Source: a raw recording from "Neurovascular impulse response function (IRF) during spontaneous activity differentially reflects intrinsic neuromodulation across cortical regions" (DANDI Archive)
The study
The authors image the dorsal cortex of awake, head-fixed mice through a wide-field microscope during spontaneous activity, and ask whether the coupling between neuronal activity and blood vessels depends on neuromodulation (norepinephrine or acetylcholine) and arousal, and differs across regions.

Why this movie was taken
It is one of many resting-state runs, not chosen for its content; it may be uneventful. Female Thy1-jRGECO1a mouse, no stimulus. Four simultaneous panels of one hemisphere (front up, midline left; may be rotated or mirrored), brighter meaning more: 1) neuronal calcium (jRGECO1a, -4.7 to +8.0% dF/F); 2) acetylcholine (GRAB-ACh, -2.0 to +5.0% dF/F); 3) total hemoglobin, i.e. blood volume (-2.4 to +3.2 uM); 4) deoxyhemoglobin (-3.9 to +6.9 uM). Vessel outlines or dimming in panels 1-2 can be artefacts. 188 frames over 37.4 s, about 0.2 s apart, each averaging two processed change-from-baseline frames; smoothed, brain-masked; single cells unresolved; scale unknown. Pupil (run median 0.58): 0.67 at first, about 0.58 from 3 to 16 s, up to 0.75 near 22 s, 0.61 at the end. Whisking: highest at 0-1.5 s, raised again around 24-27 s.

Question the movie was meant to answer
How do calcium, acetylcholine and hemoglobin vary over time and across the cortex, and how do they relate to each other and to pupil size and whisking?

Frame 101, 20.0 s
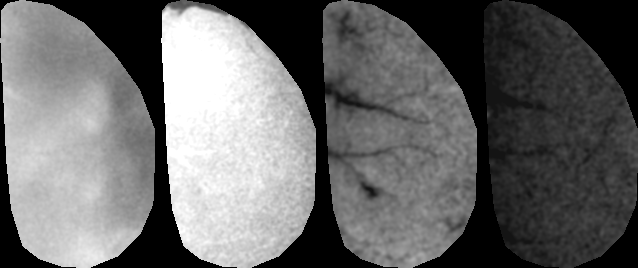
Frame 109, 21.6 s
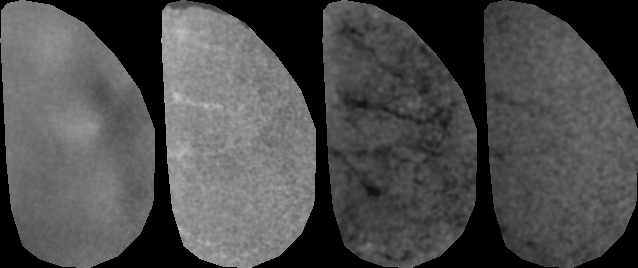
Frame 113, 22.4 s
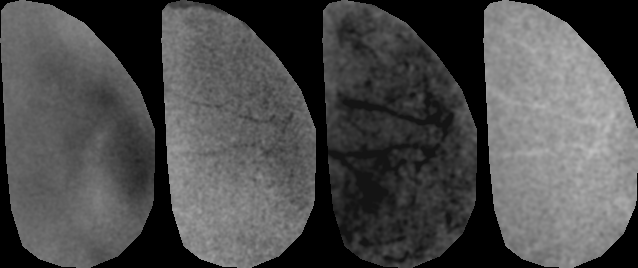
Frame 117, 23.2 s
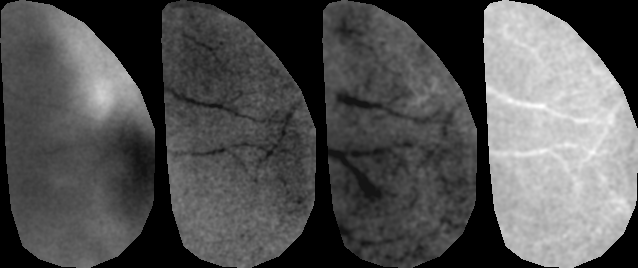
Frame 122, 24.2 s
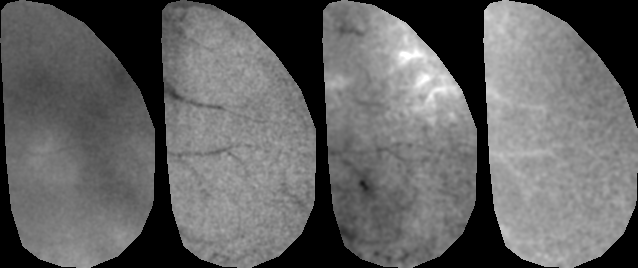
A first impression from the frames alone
The two blood-volume collapses empty different parts of the vascular tree. Seen: in the first collapse (20.0-23.4 s) the midline veins and a posteromedial tributary lose most total hemoglobin. At 22.4 s the branching network is depleted too, but by 23.2-23.4 s the tissue has partly recovered and the vein lines remain the darkest. In the second collapse (28.8-30.0 s) the lateral trunk and fine posterior network empty, while the midline end of the frontal vein stays full and the posteromedial tributary is not singled out. Both end in a similar hemisphere-wide deoxyhemoglobin high (23.4 and 30.6 s). Known: noradrenergic constriction acts mainly on arteries and arterioles, while veins change volume with inflow, outflow pressure and compression. Inference: similar oxygen troughs near pupil peaks may come from different mechanisms, one with venous emptying added and one mainly arterial. Averaging total hemoglobin over a region would hide this. Movement could have added to the first collapse.

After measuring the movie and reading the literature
Midline veins can empty before blood volume drops
In one mouse, two of two episodes of clear pupil widening came with a sudden loss of blood from the large midline veins, beyond a smaller loss in the surrounding tissue; a later drop in blood volume only seemed to spare these veins because they had started it overfilled.

What could not be tested comes first: raw-image registration, vessel diameter, norepinephrine, locomotion and pressure. The cause of any vessel's emptying is therefore open.

The two drops in cortical blood volume are real and their maps differ. Around 22.4 s midline veins and the posteromedial vessel are emptiest and stay so at 23.2-23.6 s while tissue recovers. Around 29.8 s the medial frontal vein sits near its run baseline while arteries, fine branches and the lateral trunk are low.

The reader's mechanism needs changing. Panels show change from a whole-run baseline, and the medial frontal vein stood at +1.8 uM before the second drop. Measured from the seconds before each drop, midline veins lose similar amounts, -2.6 and -2.0 uM in the medial frontal vein, and the vein weights are 0.13 and 0.11. A common earlier baseline keeps the difference (0.17 against 0.03), so the choice of baseline decides the answer. Display clipping hides the full depth of the first venous loss. The second drop was not purely arterial: its lateral trunk is a parallel artery and vein, and both emptied.

What sets the first episode apart is an early venous fall. At 20.0 s the medial veins drop 0.99 uM more than their surround; tissue also falls, by 0.79 uM, and reaches its trough 2.4 s later. Darkening is single-signed and centred on veins, but the frontal rim and a frame-wide flash suggest movement at onset. The same mouse repeats this in rec_16123976 at 40.5 s, then arteries dilate and veins refill.

Counting narrows the claim. In three movies of this mouse, two falls reach 0.9 uM, in two of two pupil-rise episodes. Only 2 of 10 acetylcholine peaks have a fall above 0.55 uM, and the 26.2 s peak with high whisking has filled veins. Two further movies are only compatible. Two-frame (three in rec_16123976) averaging cannot create vein-specific maps, but baseline subtraction can create the apparent vein sparing, clipping enlarges the blob, and clips were chosen from pupil-variable halves of runs, so frequencies do not generalise.

I infer, at about 0.6, brief draining-vein emptying superposed on recurrent troughs. The record does not mention vessel classes; the paper was not found. Eyre and colleagues (PMC11931294) already describe an early HbT fall in large midline veins at locomotion onset, with later rise. This is a further case of that kind, plus a caution about baselines near the midline.

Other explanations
A. Two mechanisms as the reader put it (venous plus arterial against mainly arterial). For: absolute medial maps, trough 2 artery 0.17, vein 0.01; common pre-arousal baseline 0.17 against 0.03 for vein. Against: event-local baselines give 0.13 against 0.11; lateral veins empty in trough 2. Probability as stated 0.2; its 'venous component added to trough 1' half is retained above.
B. Image displacement, defocus or other frame-wide artefact. For: rim step and flash near 20.0 s; no raw registration. Against: unipolar vein-centred profiles, little gradient-like variance, veins stay low to 23.6 s and refill smoothly. Probability 0.15 as main cause; contribution at 20.0 s is plausible.
C. Spectroscopic or path-length error in large veins. For: HbT is a two-wavelength estimate. Against: veins read low at both low (20 s) and high (23 s) deoxyhemoglobin, and not at the still higher 30.6 s. Probability 0.05-0.1 (may coexist with the above).
D. Dural vessel rather than pial vein, for the posteromedial tributary only. For: weaker deoxyhemoglobin contrast, blunt end, independent dimming in rec_16123975. Cannot tell.

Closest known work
PMC11931294 (Eyre 2025, opened: abstract, introduction and passages) is nearest. Same: awake head-fixed mice, widefield HbT, early HbT fall in large midline draining veins before a regional HbT rise, with later rise above baseline; meningeal veins fall too and do not overshoot. 2343 locomotion events, 40 mice. Differs: triggered by locomotion, thinned-skull window, no acetylcholine or calcium sensor, no account of recurrent troughs. That paper also says a published map from an earlier widefield study looks similar. Left as new: only the pairing with acetylcholine and pupil, and the dependence of the next trough's map on prior vein filling, each from one or two events.
PMC6893036 (passages read): locomotion lowers frontal cortical blood volume and raises oxygenation; the passages do not report the vein fall.
PMC4181491 (search abstract only): most dural vessels constrict in locomotion.
PMC10923894 (search result only): noradrenergic and serotonergic effects on neurovascular coupling, not vein-specific.

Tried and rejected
Circular-shift correlations of vein-minus-surround with acetylcholine: negative in three movies but at different lags (3.0, 3.0, 0.3 s); pupil not significant in two of three, and the strong value in rec_16123975 (-0.88) is dominated by a slow shared trend. Event counting then rejected the idea that acetylcholine peaks or whisking in general bring the dip. A deoxyhemoglobin-based vein map alone first labelled the lateral trunk venous; a hyperemia-based artery map from another movie showed a parallel artery. Earlier wording that tissue was unchanged during the dips was wrong: it fell 0.79 and 0.98 uM. Earlier wording that all six later troughs in rec_16123976 lack a preceding dip was also wrong: the 4.5 s trough follows a -0.70 relative fall, although tissue was rising then. Mouse 207: medial vein-minus-surround -0.71 uM at 0-4 s (large pupil) against -0.06 late, lateral veins flat, but parenchyma was hyperemic (+2.24), so only compatible. rec_16124008 not measured because of straight window-edge lines. First script failed on an import.

